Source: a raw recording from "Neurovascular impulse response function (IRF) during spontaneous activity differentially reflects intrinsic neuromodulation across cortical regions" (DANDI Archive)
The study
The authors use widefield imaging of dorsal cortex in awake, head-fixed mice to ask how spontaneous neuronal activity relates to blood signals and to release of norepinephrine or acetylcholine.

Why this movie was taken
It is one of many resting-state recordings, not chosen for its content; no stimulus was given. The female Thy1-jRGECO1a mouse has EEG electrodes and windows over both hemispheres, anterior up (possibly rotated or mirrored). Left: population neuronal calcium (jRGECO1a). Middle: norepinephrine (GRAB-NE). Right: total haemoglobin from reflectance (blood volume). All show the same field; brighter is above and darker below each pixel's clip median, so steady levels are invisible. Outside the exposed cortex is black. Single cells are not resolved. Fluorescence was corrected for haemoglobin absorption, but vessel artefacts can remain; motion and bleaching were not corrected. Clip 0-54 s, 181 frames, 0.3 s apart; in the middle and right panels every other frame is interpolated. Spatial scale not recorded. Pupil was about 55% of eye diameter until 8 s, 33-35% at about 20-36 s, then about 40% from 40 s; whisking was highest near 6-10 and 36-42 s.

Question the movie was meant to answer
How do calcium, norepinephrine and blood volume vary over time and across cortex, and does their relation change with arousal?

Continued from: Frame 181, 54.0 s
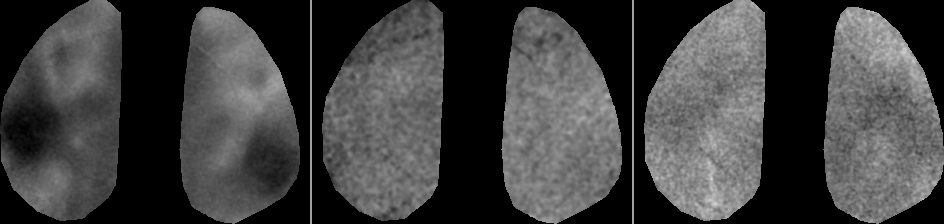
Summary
Pyramidal neurons raise local metabolic and synaptic activity, which dilates nearby arterioles about a second later. Locus coeruleus axons release norepinephrine broadly and can contract vascular muscle and pericytes (reviewed in PMC12516802). As arousal fell from its early high (0-19 s), GRAB-NE and blood volume swung oppositely across both hemispheres, with low blood at 6.0, 8.4, 11.4, 15.6 and 19.2 s, while calcium moved among patches. Blood also answered local bursts, as at 3.6-4.2 and 6.6-7.2 s.

At low arousal, neurons alternated between silence and regional bursts. Blood rose moderately to 29.4 s after a bilateral burst at 27.6-27.9 s, then followed firing in turn (30.6, 32.4, 33.9 s). With whisking, central firing from 39.3 s grew into a widespread active state lasting until 41.4 s; blood flooded central cortex by 40.2 s, and GRAB-NE then rebounded as vessels emptied by 42.0 s. Later bursts, including 47.7-48.9 and 50.7-51.3 s, were again followed by regional filling, and silence remained regional at 54.0 s.

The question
The movie answers partly. Calcium varies quickly and in patches, norepinephrine mostly broadly with local dips, and blood volume combines broad cycles with local pools. Two relations hold throughout. Regional blood follows calcium by 0.6-1.2 s (r about 0.5 after removing the cortex-wide signal), and blood opposes GRAB-NE with no resolvable lag (r -0.6 to -0.8 per hemisphere). Neither clearly changes with arousal: at 1.2 s lag the first is 0.56 at 0-9 s and 0.50 at 20-36 s, and pooled across cortex the second is -0.69 and -0.54. With few arousal changes, the clip shows no switch between the two. Zero lag at 0.6 s sampling also leaves open whether norepinephrine constricts the vessels, whether both share a driver, or whether haemoglobin contaminates the sensor, as reported for another GRAB-NE version (PMC12119086). One mutant-sensor control mouse fluctuated about as much as GRAB-NE here but was only weakly tied to blood (r about -0.2), so absorption is probably not the whole story.

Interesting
1. Branching vessels stand out during filling and emptying (20.1-21.0, 40.2-42.0 s), but tissue beside them changes in step and by about two-thirds to four-fifths as much. The movie therefore does not show dilation starting upstream. Fast two-photon measurements of arteriole diameter and capillary flow would test the order.

2. One hemisphere's blood swings are about 1.3 times larger although its calcium swings are smaller, and the same side is larger by about 1.4-1.5 in two other recordings of this mouse. Vascular supply, vascular tone or window optics may set this gain. Confidence is good for the difference, low for its cause. Matched optogenetic bursts on each side, with flow measured independently, would separate these.

3. GRAB-NE dips locally about a second after bursts (22.2, 47.4, 48.6 s), sometimes far more where blood rises less. This could mean local norepinephrine loss or activity-linked acidification. In the mutant-sensor mouse, local fluorescence rose rather than fell with blood (r about +0.5), which argues against absorption, though in one animal without calcium imaging. Confidence is low to moderate. Mutant sensor together with calcium imaging, a pH sensor and imaging of locus coeruleus axons would distinguish them.

